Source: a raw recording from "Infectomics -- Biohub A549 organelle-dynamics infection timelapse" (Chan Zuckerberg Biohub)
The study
Live A549 human lung adenocarcinoma cells carrying fluorescent reporters are filmed by light-sheet fluorescence and label-free microscopy, to follow organelles and other cell structures over time with and without virus. With this marker, the plate had uninfected cells (9 fields, well A1) and cells given dengue virus at MOI 5 (45 fields, five other wells).

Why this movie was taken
It is one field of the uninfected control, with no virus or vehicle added; it was not chosen for what it shows. Left panel: fluorescence, green = G3BP1 (cytosolic; gathers in stress granules), magenta = pAL40, a viral infection reporter. From general knowledge, not the record, such sensors are anchored in the endoplasmic reticulum and move into the nucleus once cut by the viral protease. Right panel: label-free phase, same field, one plane; not recorded in frames 2-40. 67 frames, 30 min apart, about 5 to 38 h after the other wells were infected; 0.227 µm per pixel. Fluorescence is a projection that may not span the full cell depth, at fixed contrast with gamma 0.7; the brightest parts can saturate. Bleaching, drift and focus are uncorrected. Fields of one well may overlap.

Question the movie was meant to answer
How do the distributions of G3BP1 and the infection reporter, and the cells themselves, behave over time without virus?

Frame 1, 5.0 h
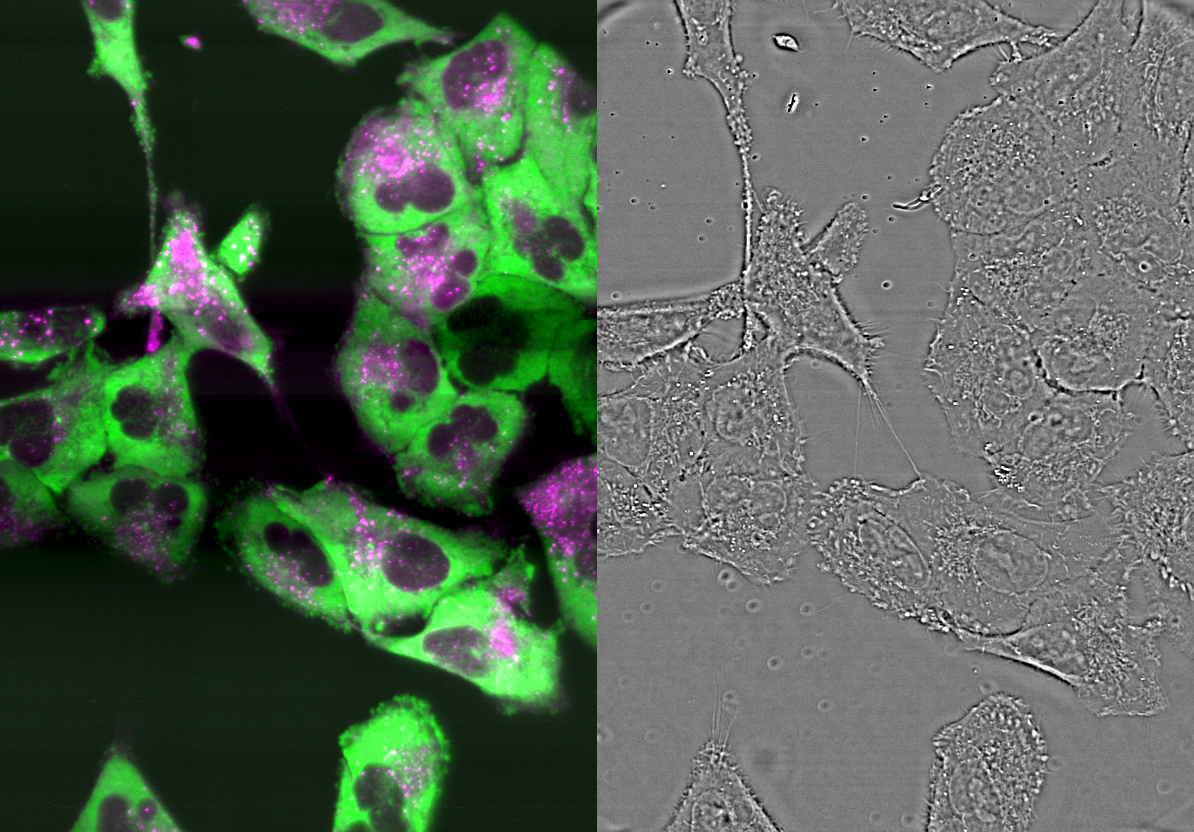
These A549 cells are in a resting, spread state, and they show what G3BP1 and the infection reporter do without virus. G3BP1 is an RNA-binding protein that normally stays dispersed in the cytosol. When stress stalls translation, it condenses with untranslated mRNA into stress granules, a response dengue virus is known from other work to suppress. Here G3BP1 fills the cytoplasm smoothly and is largely excluded from nuclei, so most cells show no clear granules.

Sensors like pAL40 are generally held at the endoplasmic reticulum until viral protease frees them to enter the nucleus. In this field the reporter sits mostly in clusters of puncta beside the nucleus, with only faint nuclear signal, as expected without protease. The puncta look more like vesicles than an ER network, so some reporter is probably in lysosomes or aggregates. Its level varies, and one cell in the right-hand island has almost none.

The cells form flat islands with close contacts, while cells at the gaps extend long, thin processes and retraction fibres. Many nuclei are lobed or multiple, perhaps from earlier division errors. A small, apparently anucleate body beside the elongated central cell carries bright spots in both channels; these could be stress granules, but overlap with reporter makes degradative vesicles or autofluorescence equally plausible.

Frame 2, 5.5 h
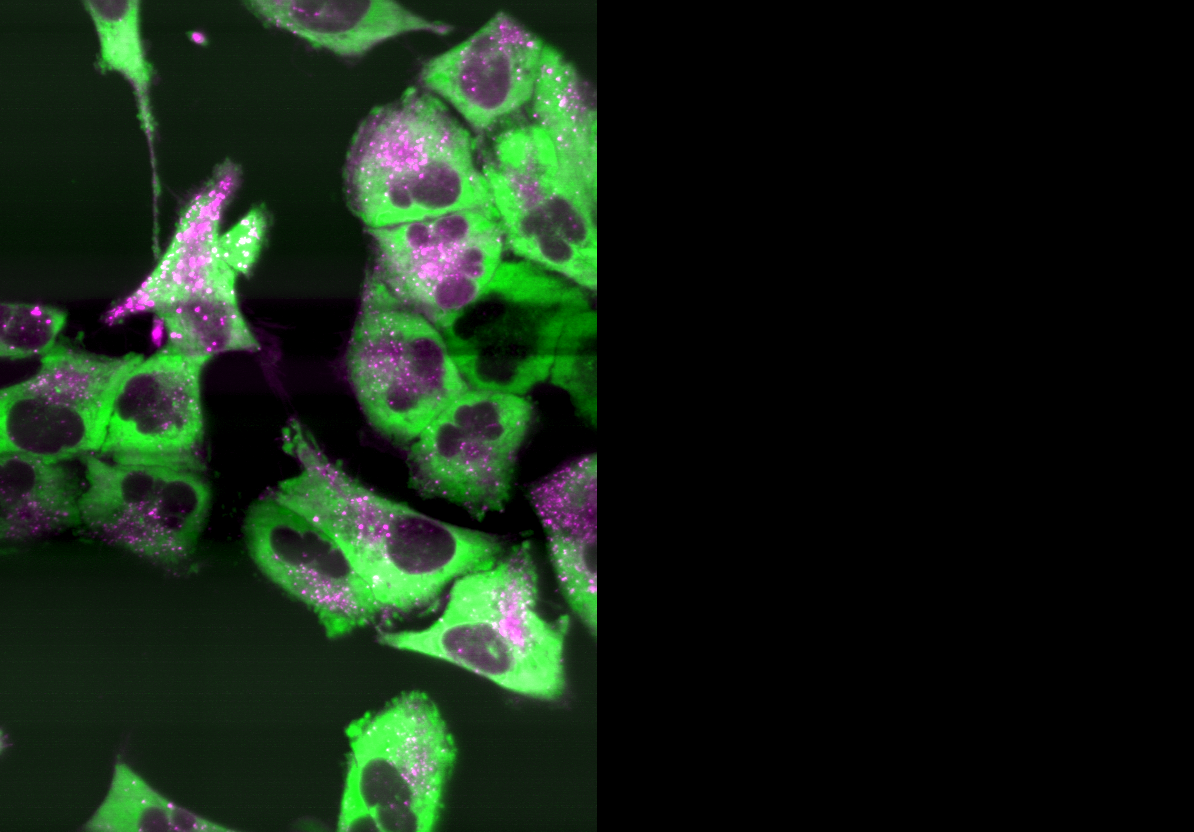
The cells stay unstressed but motile: over 30 minutes they reshape while G3BP1 remains dispersed in their cytoplasm, with no new granules evident, and the reporter does not accumulate in nuclei.

The elongated central cell changes most. It draws in its tail toward the gap and lengthens its opposite end and side arm, leaving faint reporter-bearing strands behind, probably membrane retraction fibres or a stretched tether. Its reporter, earlier massed near one end, now spreads through both arms as many discrete, rounded bodies. That fits vesicles carried along as the cell remodels, and weakens a simple ER-network reading, although a change in focus could also sharpen them. Some overlap G3BP1 signal, so they are more likely degradative compartments than stress granules.

Across the gap, a cell of the lower pair narrows its broad margin into a protrusion pointing along the same strands, perhaps under tension or while exploring. The small anucleate body keeps its double-labelled spots, leaving their identity unsettled.

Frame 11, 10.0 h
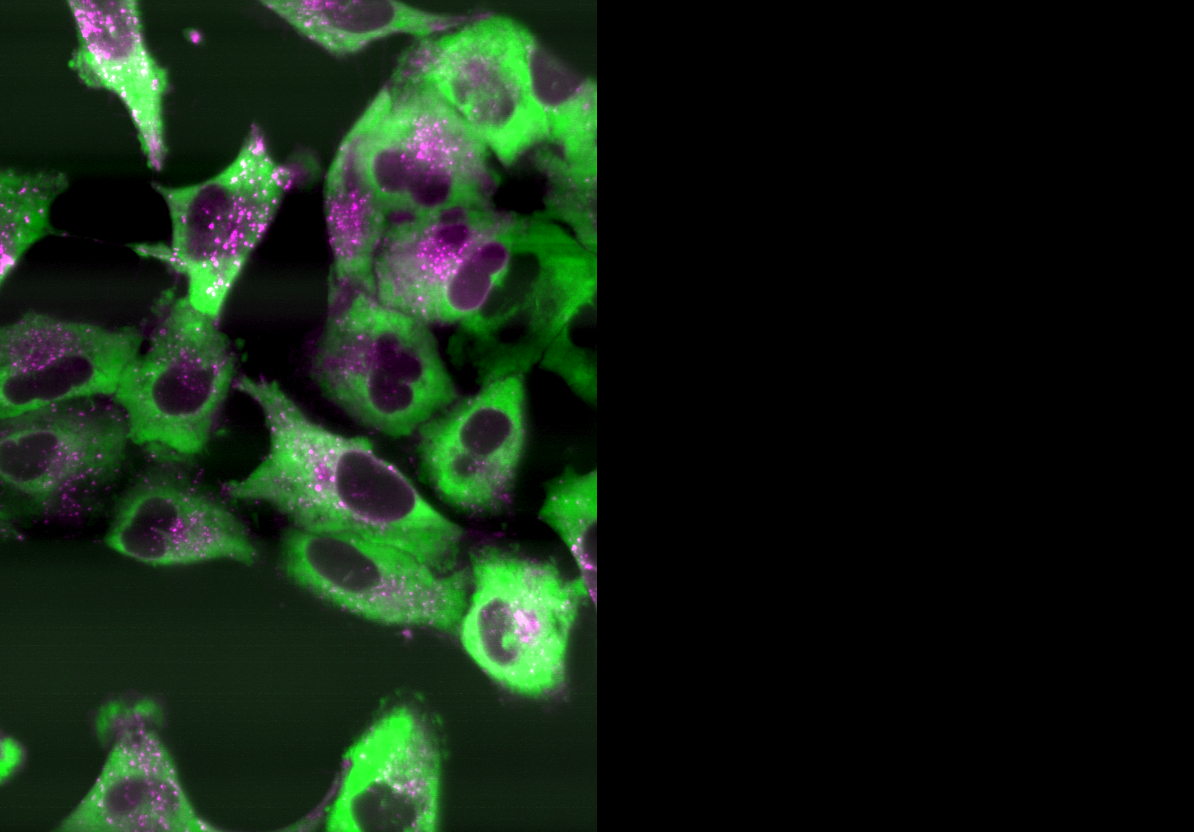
Over these 4.5 hours the uninfected cells stay migratory and unstressed: they repolarise and trade positions while G3BP1 remains largely dispersed and nuclei stay reporter-poor, with no division in view.

The central cell first draws out a thin process that meets the lower cell's protrusion, then withdraws it within an hour. It shortens and broadens, bends, and ends with its nucleus at the opposite end and an arm touching the left island, probably through actomyosin-driven retraction plus new protrusion. The "anucleate body" noted earlier now looks like a lobe of this cell, since it is drawn in as the cell rounds up. Reporter bodies move with the remodelling cytoplasm and stay discrete, again vesicle-like.

The cell at upper left fills its long tail with reporter puncta, retracts it quickly around 8.5–9 h, and brings its body into view. On the right, a cell at the top of the island elongates and slides along the island's free edge, probably using its neighbours as a guide, while a cell of the left island loosens its contacts.

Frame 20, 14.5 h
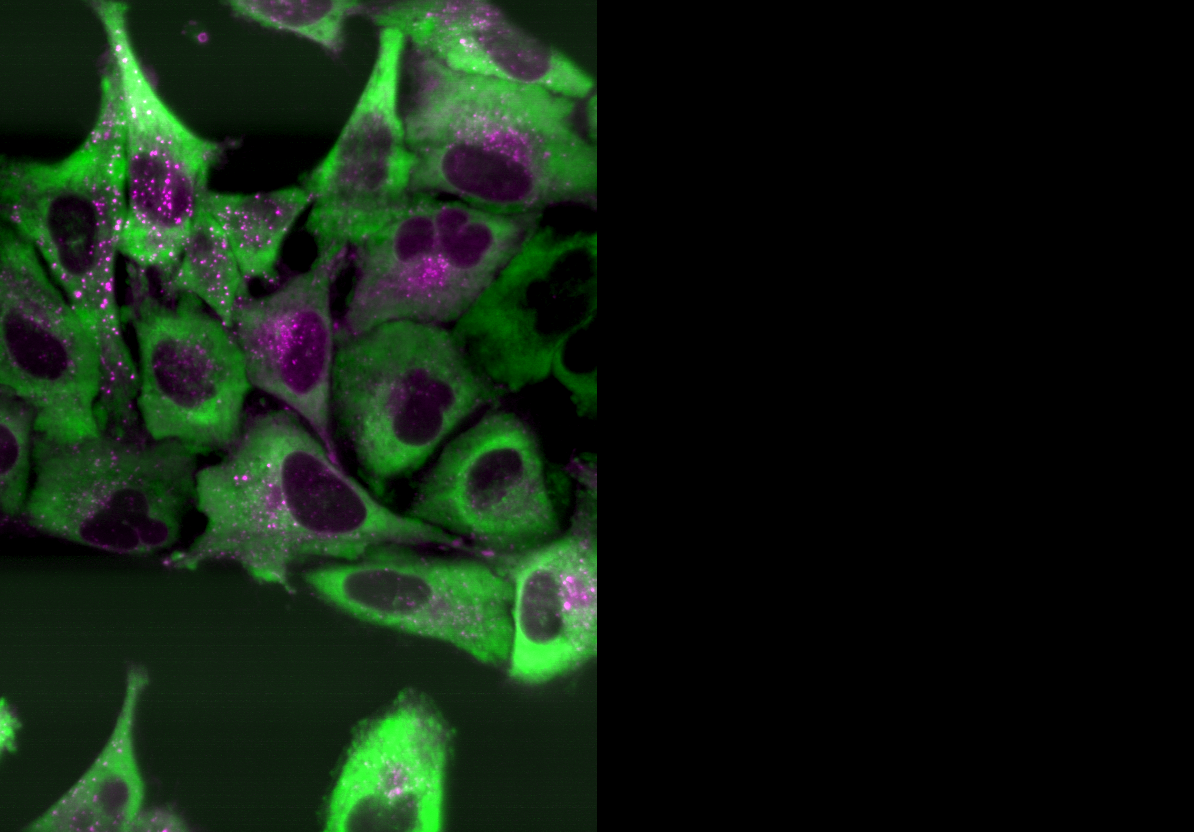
These uninfected cells keep migrating and crowd into the central gap, and one probably divides at 12–13 h. The central cell stretches until its tip reaches the right island, then detaches from its left-hand neighbours and shortens into a small spindle by 12 h. At 12.5 h the spindle is gone and two small, blebbing bodies stand in its place; they look dim, perhaps because they rise out of the projected depth, as cells late in cytokinesis would. By 13 h two small cells lie there, each with a nucleus that partly excludes G3BP1 and its own reporter puncta, and they spread side by side afterward. No metaphase was seen, so a neighbour emerging from below is not fully excluded.

The reporter-rich cell flanking the right island slips down the island's edge by 11 h, then moves into the gap, trailing a thin process. The upper-left cell advances with a long tail behind it, while another cell elongates down from the top of the island.

G3BP1 stays dispersed throughout, so this reshaping does not trigger evident stress granules. Puncta over the upper-left cell's nucleus are discrete, so they probably lie above or below it. The flank cell's nucleus has a faint reporter haze, a reminder that nuclear signal alone need not mean viral cleavage.

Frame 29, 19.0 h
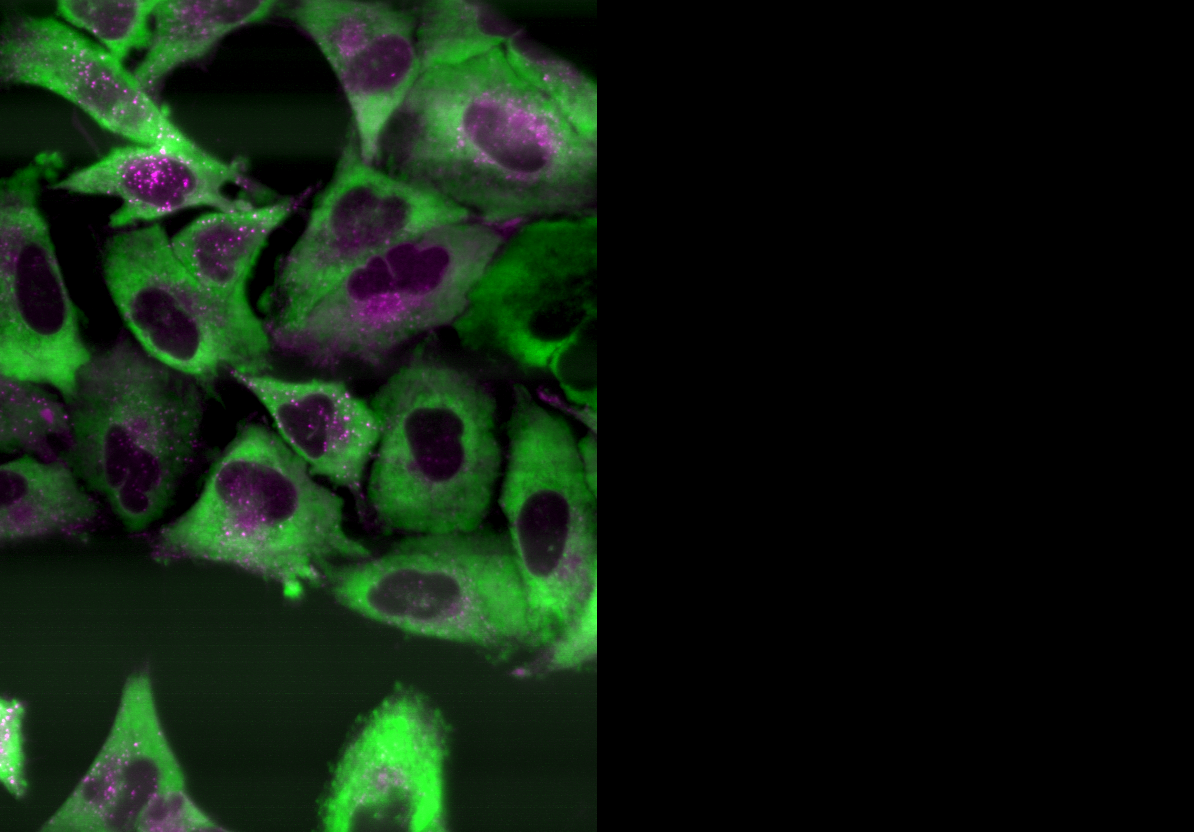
The uninfected cells keep rearranging, and the two small central cells now behave as separate, motile cells. They overlap and stretch together at 16 h, then part by 17 h, each keeping its own nucleus and a share of reporter puncta, as sisters from the probable 12.5 h division would. One settles against the left-hand neighbour. The other travels down between the islands, rounds up with surface blebs around 17.5–18 h, and is spread and tapered again by 19 h. It keeps a dark nucleus while round, so this is not mitosis, and such recovery argues against death; it probably reflects a burst of actomyosin contractility as adhesions release, followed by re-adhesion.

The reporter-rich flank cell appears to reverse direction, squeezing up past the multinucleate cell to the top of the island by 18–19 h. The puncta-filled cells at upper left retract their columns and repolarise.

G3BP1 brightens in the rounded cell, probably because it is thicker, but forms no evident stress granules. Reporter remains mainly punctate, without sustained nuclear filling.

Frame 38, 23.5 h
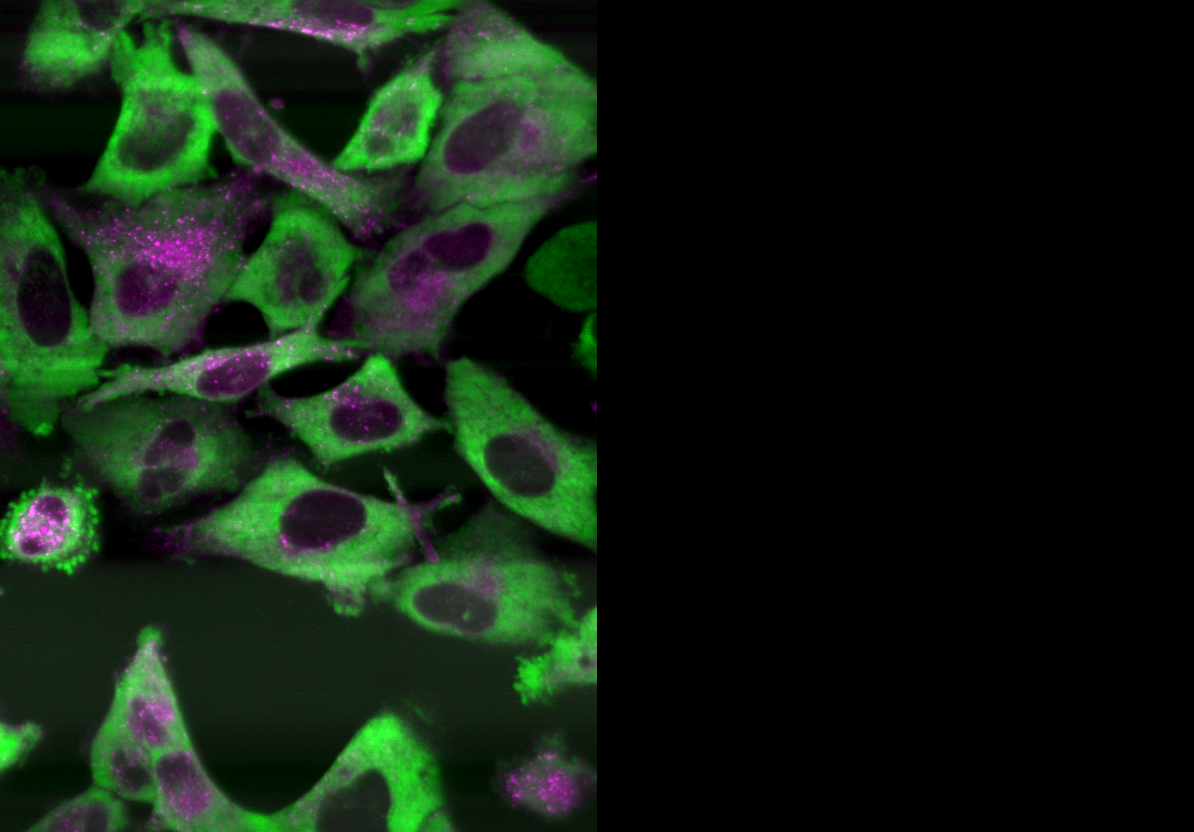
One uninfected cell divides in this interval and another has just rounded up, while the rest keep migrating and filling gaps that neighbours leave. At the lower left, a spread cell with an interphase nucleus at 22 h is rounded by 22.5 h, with G3BP1 mixed through it around a small dark centre and reporter bodies scattered about that centre, as expected once the nuclear envelope opens around condensed chromosomes. Two bodies lie there at 23 h, and G3BP1 is again excluded from nuclei by 23.5 h. In the right island, the nearly reporter-free cell is flat at 23 h and rounded at 23.5 h, and no dark nucleus remains visible in it, so it may be entering mitosis.

As the left-hand cell moves away and up, a large reporter-rich cell enters from the left margin by about 20 h, pushes past the multinucleate cell and occupies the space by 23 h. Its puncta cluster sits ahead of the nucleus, as expected for lysosome- or Golgi-related vesicles around a forward-facing centrosome, though no marker shows this. The small puncta-rich cell from upper left stretches and compacts as it squeezes downward, ending as a thin spindle.

At the left edge, a cell is rounded and blebbing by 23.5 h; its G3BP1 knobs are blebs, not stress granules, and its nucleus is still dark. A reporter-rich body low in G3BP1 appears at lower right, perhaps the edge of a cell coming into view. Elsewhere G3BP1 stays dispersed, and faint nuclear reporter haze persists without virus.

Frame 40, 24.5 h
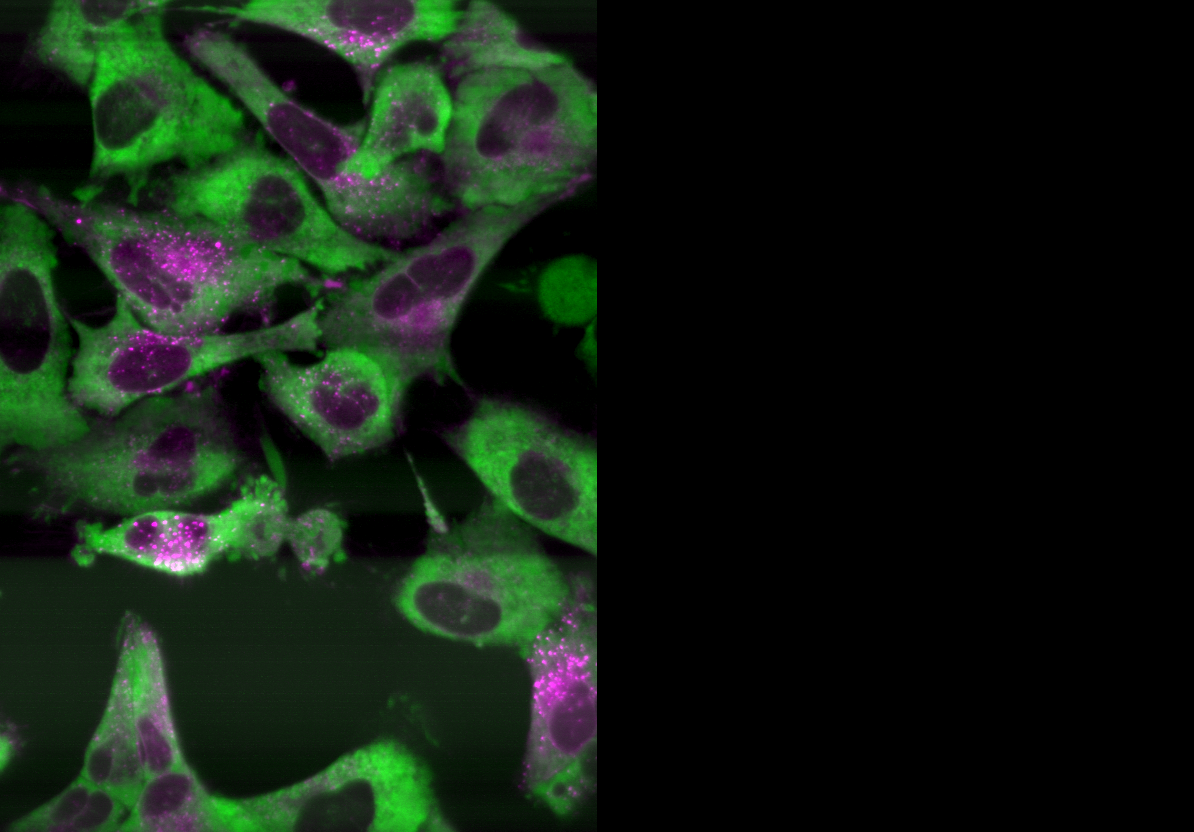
Another uninfected cell divides here, and its stages are unusually clear. The broad cell below the multinucleate neighbour still has an intact interphase nucleus at 23.5 h. By 24 h it has rounded, and G3BP1 fills it except for a short dark bar. That bar is probably the metaphase plate: once the envelope breaks down, G3BP1 can mix everywhere except among the packed chromosomes. By 24.5 h two small, blebbing bodies lie side by side across the plate's axis, joined at a narrow waist, as expected in late cytokinesis. Reporter bodies scatter around the plate at 24 h, which would help share them between daughters. G3BP1 forms no clear granules.

The blebbing cell from the left edge elongates and crawls in until its knobbed front meets one daughter, so it was not dying at 23.5 h. The reporter-rich body at lower right spreads into view as a nucleated cell. The reporter-free cell at the right edge stays round, with G3BP1 filling it evenly.

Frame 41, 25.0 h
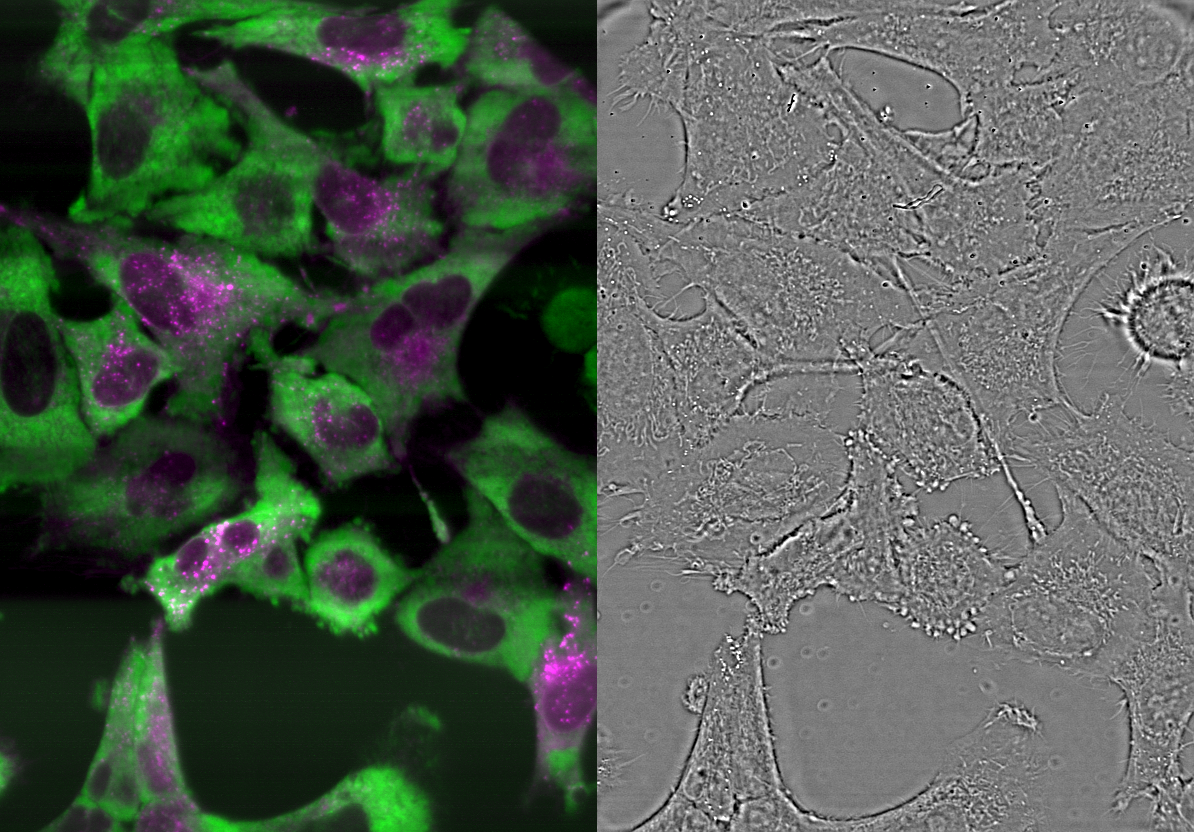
The daughters are leaving mitosis: within 30 minutes the right-hand one flattens into a broad cell with a distinct nucleus that excludes G3BP1. This indicates a re-formed nuclear envelope, with G3BP1 now held back in the cytoplasm, and it strengthens the division reading. The returned phase view shows beaded blebs along its free edge, so cortical contractility probably persists while it re-adheres. Its sister is probably the small nucleus partly hidden beside the reporter-rich, two-lobed cell; overlap makes its outline uncertain.

Neighbours keep remodelling. The elongated left-hand cell pulls in its long arm and compacts, while the long cell near the top moves its nucleus and puncta toward its lower end as its rear thins, as in forward migration.

In phase, the round cell at the right edge stands tall on radiating retraction fibres. It is the nearly reporter-free island cell, round since 23.5 h. G3BP1 fills it with no dark nucleus, whereas blebbing interphase cells here keep one, so it is more likely mitotic than failing, though no chromosome marker decides. G3BP1 forms no evident granules, and reporter remains mainly punctate.

